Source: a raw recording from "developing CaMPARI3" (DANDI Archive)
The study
CaMPARI is a fluorescent calcium sensor that violet light converts permanently from green to red while calcium is high. Its fluorescence also dims reversibly on binding calcium, the opposite sign to GCaMP. To develop CaMPARI3, the authors expressed CaMPARI1 and candidate variants in mice with viral vectors and compared them by two-photon imaging of living visual cortex.

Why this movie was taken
It is one of many recordings for that comparison, not chosen for what it shows, and may be uneventful. Mouse phpV7-4 (P60) carries CaMPARI1 variant 7, delivered by retro-orbital PHP.N virus; 140 um deep, 950 nm, during visual stimulation of unrecorded type and timing. Left: fluorescence; active neurons would darken. Right: same area, fall below each pixel's 85th percentile in this clip, in noise units (1 black, 11 white), so a calcium rise would look white. Noise mottle, tissue movement, bleaching, stray light or vessel shadows can also show; motion and bleaching are uncorrected. 150 frames, 0-59.6 s, 0.4 s apart, each averaging 12 raw frames, with smoothing; a 172x172 px crop of 512x512, placed using the authors' traces, so not a random sample. Scale not recorded; the picture may be rotated or mirrored.

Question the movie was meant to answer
Does the sensor's fluorescence change during visual stimulation and, if so, where, when and how strongly?

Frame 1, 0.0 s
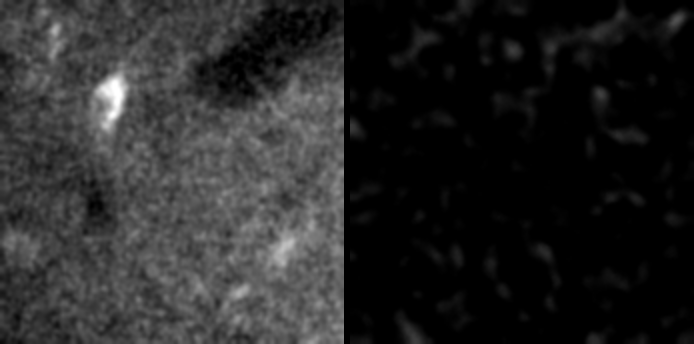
Neurons in the upper layers of this living mouse visual cortex carry CaMPARI1 variant 7, and in this first frame they show no convincing calcium rise. One strongly expressing cell stands out, its sensor forming a bright, uneven rim around a dimmer centre, probably cytoplasm around a nucleus that holds less sensor. A few fainter bodies lie elsewhere. The grainy glow between them is probably neuropil, the mesh of fine dendrites and axons that also contain sensor. The broad dark band is probably a blood vessel, which has no sensor and shadows tissue beneath it; the small dark patch below the bright cell could be another vessel or an unlabelled cell body.

When visual input drives a neuron to spike, voltage-gated channels admit calcium. In CaMPARI, calcium-loaded calmodulin then binds its partner peptide and the fluorophore dims, recovering as pumps and exchangers clear the calcium. The experiment asks whether stimulation produces such dips. Violet light would be needed for permanent conversion, and none is described here.

At present the fall map is nearly black, with nothing filling the bright cell. Its weak patches are scattered or follow the vessel edge, fitting noise or slight tissue movement better than firing. Stimulus timing is unknown, so this need not be a pre-stimulus baseline.

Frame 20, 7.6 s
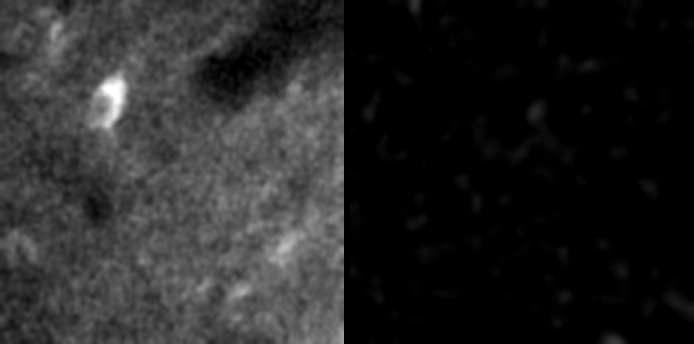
The neurons stay near resting calcium through these 7.6 s, as far as this sensor can report. The strongly expressing cell keeps its bright rim, and the fall map never fills its outline, so there is no sign of a calcium load large enough to dim it. The map's faint specks change place from frame to frame, and a slightly denser scatter at 6.4 s spans the field without outlining any cell, then fades; noise or small tissue movement explains this better than firing. The vessel-edge patches seen at the start are gone by 1.2 s, which supports that reading.

Because the map compares each pixel with near its highest level in the clip, near-black means the sensor is close to its brightest, consistent with low calcium, although little bleaching early on would look the same. Sparse spikes could still go undetected.

A fainter cell near the edge now shows a ring too, probably cytoplasm around a sensor-poor nucleus. The small dark patch trails into a faint streak, making a capillary more likely.

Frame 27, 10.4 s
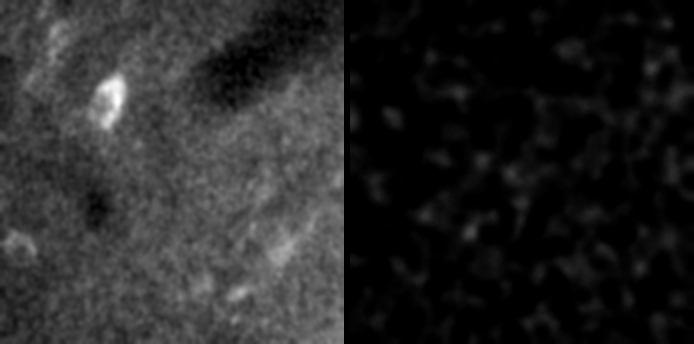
The neurons still show no convincing calcium rise. At 10.4 s a faint patch in the fall map overlaps part of the bright cell, but it is no stronger than specks elsewhere and does not fill the cell. It could be a small calcium-driven dip, but noise or movement explains it as well, since a slight shift at a bright rim also lowers the signal.

The weak falls become denser across the tissue around 8.4-8.8 s, thin out by 9.6-10.0 s and return at 10.4 s. Synchronous input could raise calcium throughout the neuropil, and a little extra blood above could dim it too; this scatter outlines no cell or process, and at about 1% of the tissue's brightness it is hard to tell from noise.

Meanwhile, the ring-shaped cell near the edge looks clearer, and a thin streak, possibly a neurite, lengthens near a fainter body. The ring is only slightly sharper than it usually is, so noise could produce this as well as a small shift of the living brain in depth.

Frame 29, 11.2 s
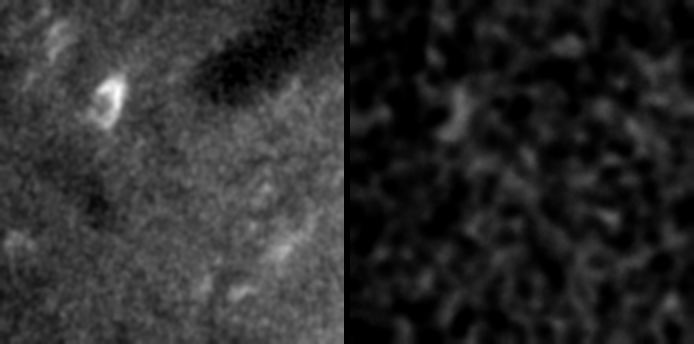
The tissue dims weakly almost everywhere over these 0.8 s, and the strongly expressing cell now takes part. The fall map fills in by 10.8 s and becomes denser by 11.2 s, when a pale crescent follows one side and the lower end of that cell's rim. By then the tissue is nearly 4% and the cell about 6% below their brightest. The crescent lies largely on the thickest, brightest cytoplasm, where a shared fractional loss removes the most signal, so it need not mean that this cell has fired.

Two shared causes are likely. Active neuropil, loaded with calcium, would dim the sensor throughout the mesh; or extra blood in vessels above could absorb light, as happens in mouse visual cortex labelled with calcium-insensitive GFP (PMC12119086). A change of depth alone fits less well, because fine, even neuropil should not dim everywhere while keeping its texture. The cells keep their outlines within the usual variation, apart from a very small displacement of the bright cell. A modest calcium rise in its cytoplasm remains possible but is not needed.

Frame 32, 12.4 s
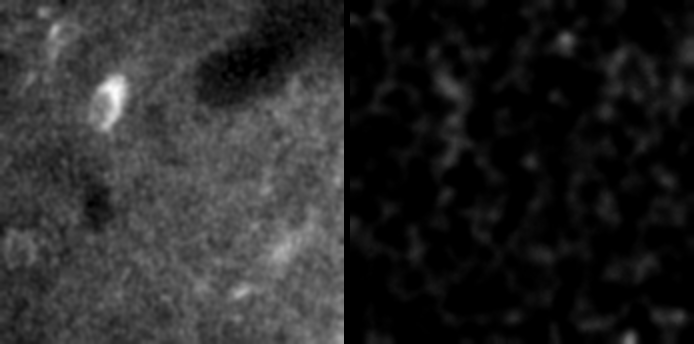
The tissue's weak, widespread dimming is about half reversed over these 1.2 s, while the strongly expressing cell recovers a little more slowly. The fall map thins steadily but is not yet black at 12.4 s. A fading of shared neuropil calcium, or the clearing of extra blood above, could both restore signal across the field in this way.

The crescent on the bright cell breaks into a faint chain that runs above and below it, which cytoplasmic calcium in the soma alone would not do. Yet the cell is still about 4% below its brightest, against about 2% for the tissue, so a small calcium load clearing slowly is possible. The fainter cell near the edge and the small sensor-free patch look somewhat different from frame to frame, but no more than usual, so they do not show that the brain moved out of focus and back. A weak patch at the border of the tissue in view matches no clear cell, and smoothing between frames can prolong noise.

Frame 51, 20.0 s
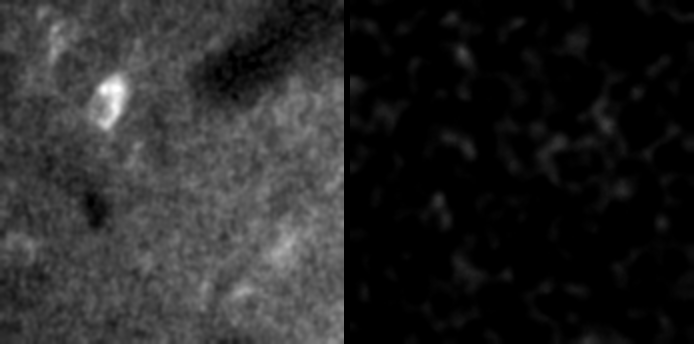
The neurons show no convincing calcium rise over these 7.6 s, and the sensor across the tissue returns to near its brightest level. The fall map keeps thinning to almost black at 16.0 s, by when the strongly expressing cell has also recovered fully, a second or two after most of the tissue. This return shows that the dimming near 11 s was reversible and argues against substantial bleaching so far. It does not by itself distinguish a shared loss of light from a calcium dip.

Weak falls reappear by 18.8-20.0 s, but they are scattered and do not outline the strongly expressing cell, whose rim stays bright. The fainter cell near the edge shows its ring clearly at 14.8 and 17.6 s and less clearly at 13.6 and 18.8 s, which may be small depth shifts or simply noise in a dim cell. At 16.0 s the small dark patch again trails into a dim streak, which still suits a capillary. Sparse spiking could remain below detection.

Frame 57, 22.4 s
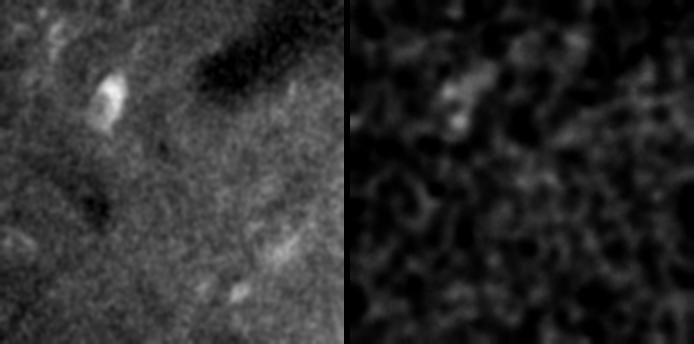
The tissue dims weakly and widely again, about 11 s after the first such episode, and the strongly expressing cell dims with it, already more deeply. The fall map stays nearly black until 21.2 s, rises slightly at 21.6 s, then fills in quickly by 22.4 s, when the neuropil is about 4% and the cell about 8% below their brightest. The strongest patches cover one side and the lower end of that cell. A cytoplasmic calcium rise, on top of neuropil activity or of a shared loss of light to extra blood, could produce this pattern.

Movement may contribute. A thin process, probably a dendrite, becomes clearer at the cell's upper end from 22.0 s, which calcium in this cell would not do, and the cell's outline looks slightly blurred. Its fall patch also runs beyond the cell toward the large vessel. But the rest of the tissue has not visibly shifted, and the small sensor-free patch, stretched at 20.8 s before any dimming, is no longer unusually long now. The other bodies do not dim clearly more than their surroundings. Recovery within an unchanged outline would support calcium.

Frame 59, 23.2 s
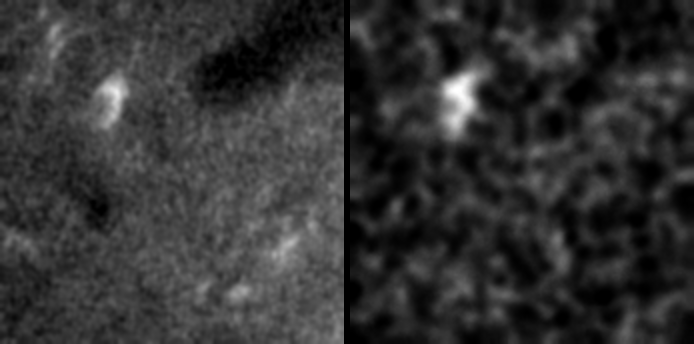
The strongly expressing cell now dims much more than the tissue around it, making this the best candidate so far for a calcium rise in a single neuron. Its fall patch strengthens at 22.8 s, then by 23.2 s merges across most of the cell body and reaches the top of the map's scale. The neuropil deepens its own fall to about 5%, while the cell loses close to 30% of its signal above that surrounding tissue. A burst of spikes could do this: calcium entering faster than pumps remove it would leave more sensor in its dim, calcium-bound state. The build-up over three or four frames fits, though smoothing blurs the onset.

The loss reaches every part of the cell, near side, far side, upper rim and lower end, while its outline stays in place. That is what calcium throughout the cytoplasm should do, and it weighs against a simple sideways shift. The thin process at its upper end is still clearer than usual, so a small change of depth is not excluded. Whether visual input drove the fall cannot be told without stimulus timing.

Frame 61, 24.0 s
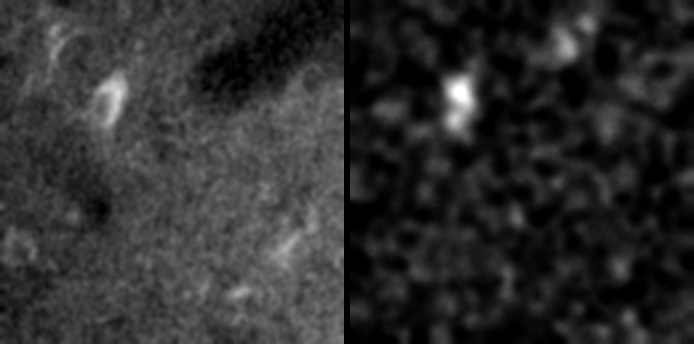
The strongly expressing cell passes its lowest point at about 23.6 s, some 30% down above its surroundings, just as the tissue around it begins to recover. Its fall patch is still near the top of the map's scale at 24.0 s, though narrower and split into two lobes within the cell body. The neuropil has come back only slightly by then, about 4% below its brightest against a low of about 5%, so the two are still falling and rising nearly together.

What separates them is depth, and a short lag. If all the tissue lost the same fraction, through extra blood above or a shared loss of light, the cell would fall by less than half as much as it does. Calcium entering this neuron could supply the rest, and slow release by the sensor could hold it down: purified CaMPARI1 lets calcium go at about 0.3 per second (PMC6202339), although variant 7 may differ.

The cell still keeps its shape, and the two lobes lie mainly where its cytoplasm is brightest. A new patch beside the large vessel matches no cell and probably reflects the vessel's edge widening or moving a little.

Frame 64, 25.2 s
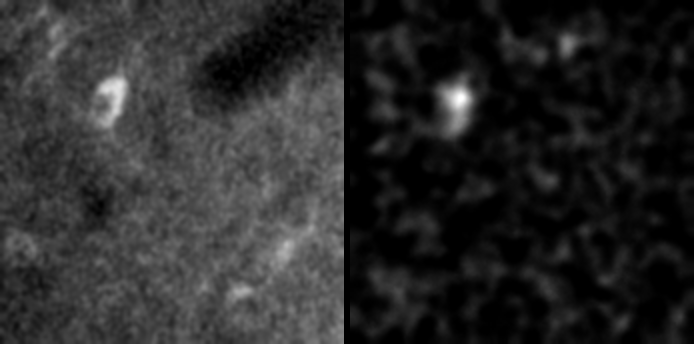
The strongly expressing cell remains dim, still about a quarter below its normal signal above the tissue, while the surrounding neuropil has recovered only about half of its own loss and pauses there. Its fall patch weakens by about 24.4-24.8 s, then strengthens again at 25.2 s without spreading into the tissue. Renewed firing before the first calcium load had cleared could do this: more calcium enters, and more sensor returns to its dim state. The average over the whole cell body barely changes at 25.2 s, however, so the rebound is a redistribution more than a deeper dip.

The position of the dip is a caution. It centres on the inner side of the rim and the cell's middle, extends to the lower end, and largely spares the bright upper rim. Calcium throughout the cytoplasm should dim the whole rim. At this moment the cell also sits slightly displaced from its usual outline, although the rest of the tissue does not, so a small local shift probably shapes the rebound. The vessel-edge patch fades gradually, as expected if the change there is settling.

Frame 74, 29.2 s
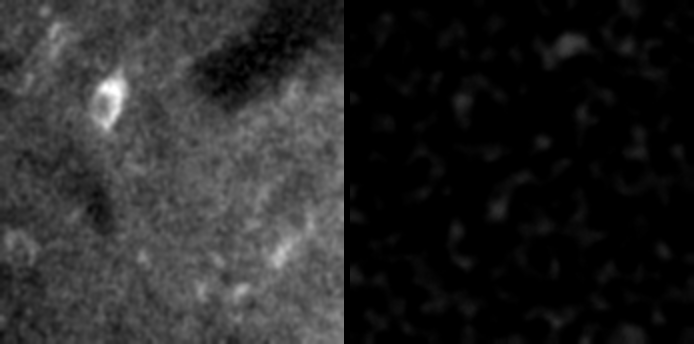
The strongly expressing cell recovers most of its brightness, as expected if calcium entry has stopped and pumps and exchangers have returned its sensor to the bright, calcium-free state. Its fall patch fades quickly from 25.6 to 27.2 s. A brief, weaker dimming follows at about 28.0 s, in the tissue and the cell together, and by 29.2 s both are close to their brightest. The main dip lasted roughly five seconds, with about three seconds from its lowest point to half recovery, and its reversal rules out lasting bleaching as the cause. The rebound at 25.2 s did not persist, so it gives little support for renewed firing.

The small displacement of the cell at 25.2 s disappears by about 26 s, while the cell is still clearly dim, and the small sensor-free patch lengthens again by 28.4-29.2 s with the cell bright. Tissue position therefore does not track the cell's dimming, which favours calcium as its main cause. The remnant at 28 s lies near the cell's dim centre, where the nucleus probably lies, and is too weak to interpret. The patch still left beside the large vessel belongs to its edge.

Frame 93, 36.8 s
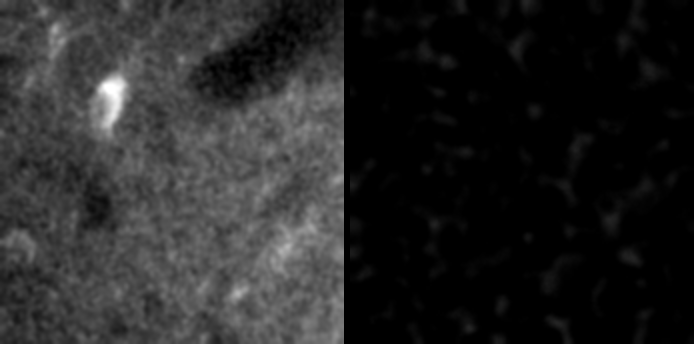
The neurons show no convincing new calcium rise, and the strongly expressing cell stays near its brightest after its earlier dip. The fall map is almost black at 30.4-31.6 s, fills with weak scatter across the tissue at 32.8-34.4 s, then clears by 35.6 s. This scatter outlines no neuron; the bright cell falls only about 3%, little more than its share of the tissue's fall of under 2%.

The faint dimming comes roughly 11 s after the onset near 22 s, itself about 11 s after the first. Repeated visual input to the neuropil could give such spacing, but so could slow vessel dilation, which in other cortical recordings cycles near 0.1 Hz (PMC11023696) and adds light-absorbing blood. Three weak, unequal episodes cannot establish a rhythm.

Small depth shifts may continue, since a faint ring-shaped cell appears near the streak at 30.4 s and fades. By 36.8 s the bright cell's rim is thinner on one side, yet the map shows almost no fall there. Modest reshaping therefore need not cause a strong dip, which slightly favours calcium at 23-25 s, though a larger shift remains possible.

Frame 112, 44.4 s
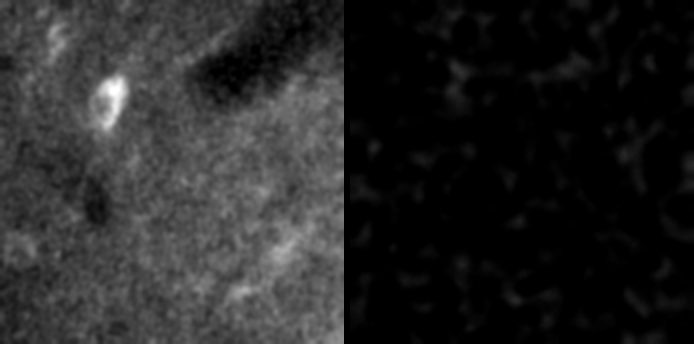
The neurons show no convincing new calcium rise over these 7.6 s, and the strongly expressing cell does not repeat its earlier dip. Weak falls scatter across the tissue at 38.0-39.2 s, thin by 40.8 s, return at 42.0 s and nearly clear by 43.2 s, but they outline no neuron. The bright cell takes part at only about 3%, close to the tissue's 2%. Their roughly 3 s spacing weakens my earlier suggestion of an 11 s rhythm and looks more like noise or small, irregular changes in neuropil activity or blood.

The faint ring-shaped cell near the streak seems to reappear briefly at 42.0 s, which may be a small depth shift. The bright cell's rim looks more open at 39.2-40.8 s, but its outline is within its usual variation, so this says little about what caused the event at 23-25 s.

At 44.4 s a faint patch touches this cell's upper rim and inner side, but it is no stronger than one at the vessel edge, so movement or noise could explain it. Sensor brightness still returns near its highest level, arguing against substantial bleaching.

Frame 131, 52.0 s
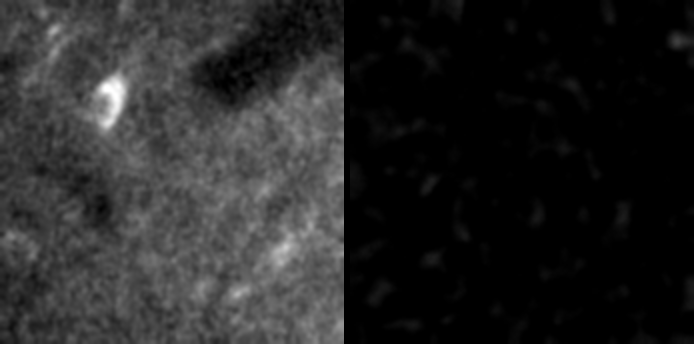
The neurons show no convincing calcium rise over these 7.6 s, and the strongly expressing cell still does not repeat its dip at 23-25 s. The faint patch on its rim at 44.4 s is gone by 45.6 s, so it was probably noise or movement. Weak falls then scatter across the tissue from 46.8 to 50.8 s and nearly clear by 52.0 s. They change place between frames and outline no neuron; the bright cell falls about 2-3% with them, hardly more than the neuropil. Weak neuropil activity cannot be excluded, but noise or a slow change in blood volume explains them as well.

The small sensor-free patch stretches into a streak by 49.6-52.0 s, the longest it has been, perhaps a small depth shift along a capillary. The strongly expressing cell meanwhile keeps its usual outline and is back at its brightest by 52.0 s, so whatever changes at the patch does not dim this cell. A faint patch over the large vessel's edge at 52.0 s matches no cell.

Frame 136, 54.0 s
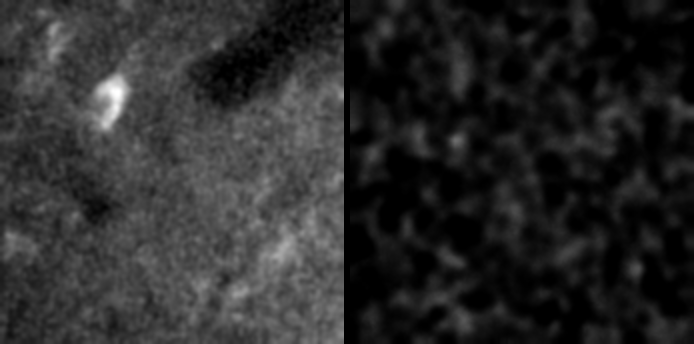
The tissue dims weakly almost everywhere again, and so far the strongly expressing cell falls only in step with it. The fall map stays nearly black to 52.8 s, begins to fill at 53.2-53.6 s and thickens quickly by 54.0 s, when the neuropil and the cell are each about 3% below their brightest. Active neuropil across the field, or extra blood above absorbing light, would dim everything together in this way. A shift in depth is a weaker explanation, since even neuropil should not darken everywhere while keeping its texture.

Other outlines change little. The fainter cell near the edge is blurred at 52.8 s, before the dimming, and no more so at 54.0 s; the small sensor-free patch is close to its usual length. The bright cell's rim opens into a hook on the far side, but as a whole it is not yet repeating its dip at 23-25 s.

The episode resembles the onsets near 11 and 22 s and would fit a multiple of their spacing, but with no clear counterpart near 43 s a rhythm remains unproven. In the earlier strong episode the cell's dip outran the tissue within about a second.

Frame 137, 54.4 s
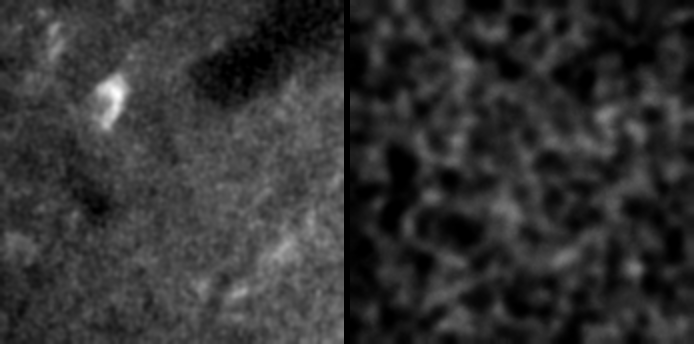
The tissue's weak dimming deepens over this 0.4 s to about 5%, still without singling out any neuron. Much of the fall map strengthens where it was already faintly raised, including patches in the neuropil and near the large vessel, as a loss shared across the tissue would do; smoothing between frames also helps patches persist. Brighter places lose more and dimmer ones less, and even the sensor-free vessel darkens slightly. That fits light lost to extra blood above, although a calcium rise spread through the neuropil would also darken the vessel's haze of scattered fluorescence. A small, faint body far from the strongly expressing cell looks more compact, but by no more than its usual variation.

The strongly expressing cell keeps its hooked rim and falls about 6%, close to what a shared fractional loss would take from so bright a cell. There is still no repeat of the cell's own dip at 23-25 s. The tissue-wide fall is already slightly deeper than in that episode, so the shared dimming and the cell's dip need not scale together.

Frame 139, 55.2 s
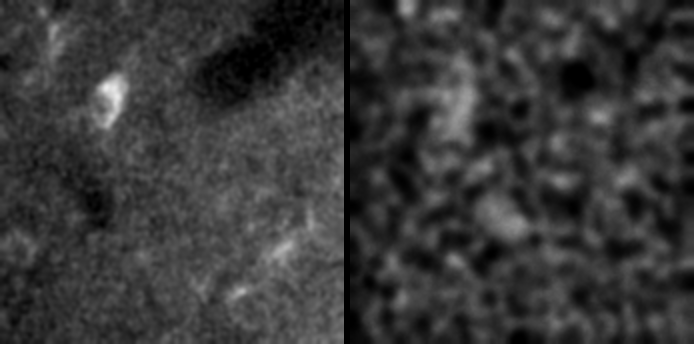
The strongly expressing cell now begins to dim more clearly than the neuropil around it, about a second after the tissue-wide dimming set in, the same order as near 22-23 s. The neuropil levels off at about 6% below its brightest, its lowest in the clip so far, while the cell reaches about 10%. Its fall patch is faint at 54.4 s, forms a band by 54.8 s and strengthens by 55.2 s. A calcium rise building in the cytoplasm would give this late, continuing fall after the shared dimming has stopped growing.

The fall is still well below the 23-24 s peak, and the band runs above and below the cell body. Calcium in the soma alone would not do that, though a process running through the plane, or the surrounding tissue's own loss, might. The cell's rim looks more like a closed ring, but its overall outline has not moved, so movement is possible without being clearly the better explanation.

A second, soma-sized patch grows in the neuropil, about 11% down by 54.8-55.2 s. It matches no visible cell, so local neuropil activity, an out-of-focus cell or smoothed noise could each explain it.

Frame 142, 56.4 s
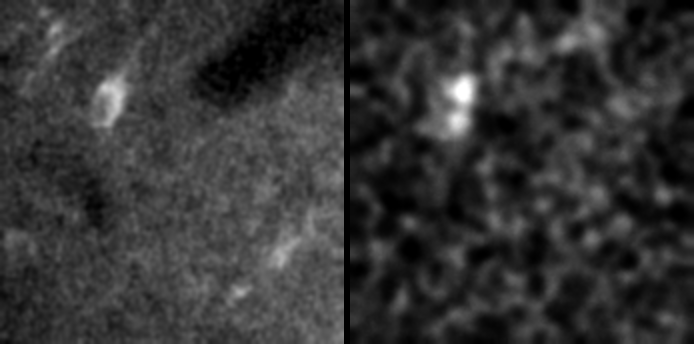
The strongly expressing cell now repeats its dip of 23-25 s: its sensor dims strongly while the neuropil only starts to recover, from about 6% to 5% below its brightest. The fall is modest at 55.6 s, strengthens sharply by 56.0 s and by 56.4 s reaches the top of the map's scale in two lobes confined to the cell body. Renewed spiking could load the cytoplasm with calcium this way. All parts of the rim have lost a quarter to a third of their signal above the tissue, and the outline is otherwise the same, as a cell-wide calcium rise predicts.

Some movement accompanies it: a thin process, probably a dendrite, becomes clearer from the cell's upper end at 55.6-56.4 s. Calcium in this cell should dim its process, not reveal it, so a small depth change probably contributes. Two dips following tissue-wide dimming also suggest a common trigger. In other mouse recordings running raises the visual responses of many excitatory neurons (PMC5030095), so body movement could both shift the brain and excite this cell.

The soma-sized neuropil patch shrinks by 55.6 s and has merged into the general mottle by 56.0 s, giving little support for a hidden active cell.

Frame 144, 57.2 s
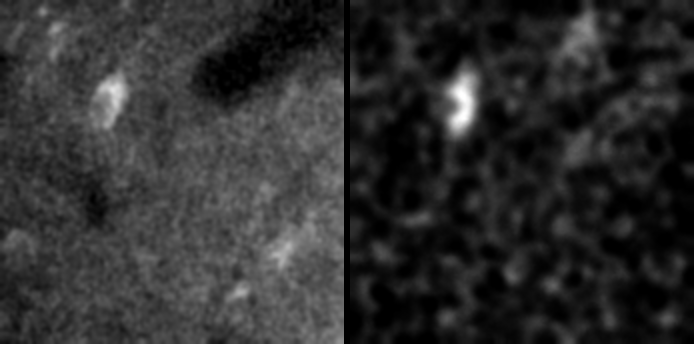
The strongly expressing cell reaches its lowest point near 56.8 s and is still strongly dimmed at 57.2 s, while the neuropil has regained only about a third of its loss. The cell is about 30% down above its surroundings, the same depth as near 23.6 s, and it bottoms out well over a second after the tissue did. Between 56.4 and 57.2 s the two lobes of its fall patch join into one crescent at the top of the map's scale, curving around the dim centre along the side facing the large vessel.

That crescent is not evidence of a one-sided loss. It lies where the cell's cytoplasm is thickest and brightest, so the same fractional fall everywhere removes the most signal there; the far side and lower end have lost as large a fraction. Calcium throughout the cytoplasm fits.

The thin process fades back to its usual contrast by 56.8-57.2 s, just as the cell is dimmest. A depth shift that revealed the process therefore does not track the dip, which gives weight to calcium that is slow to clear. Residual displacement is not excluded. The weak patch at the large vessel's edge matches no cell.

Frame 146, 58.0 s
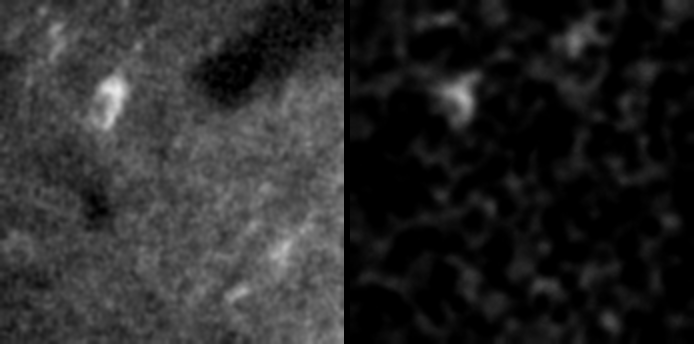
The strongly expressing cell begins to recover while the neuropil around it, still about 2% below its brightest, is also coming back. The cell's fall patch weakens steadily through 57.6 s and by 58.0 s is moderate, about two seconds after the dip became strong; the cell has regained about a third of its loss. If calcium caused the dip, pumps and exchangers would now be clearing it, returning sensor to its bright, calcium-free state.

The recovery is somewhat uneven. The lower end brightens most, while the remaining fall arches over the upper part of the dim centre. Calcium evens out quickly within a cell body, so a rise there should fade more uniformly, and a small change of depth may be adding to the pattern: the thin process at the cell's upper end is clearer again at 57.6-58.0 s. Yet the cell's outline as a whole still fits its usual shape at a lower brightness, and the difference between zones is not large. Calcium with a minor contribution from movement fits better than movement alone.

The weak patch at the large vessel's edge persists and still matches no cell.

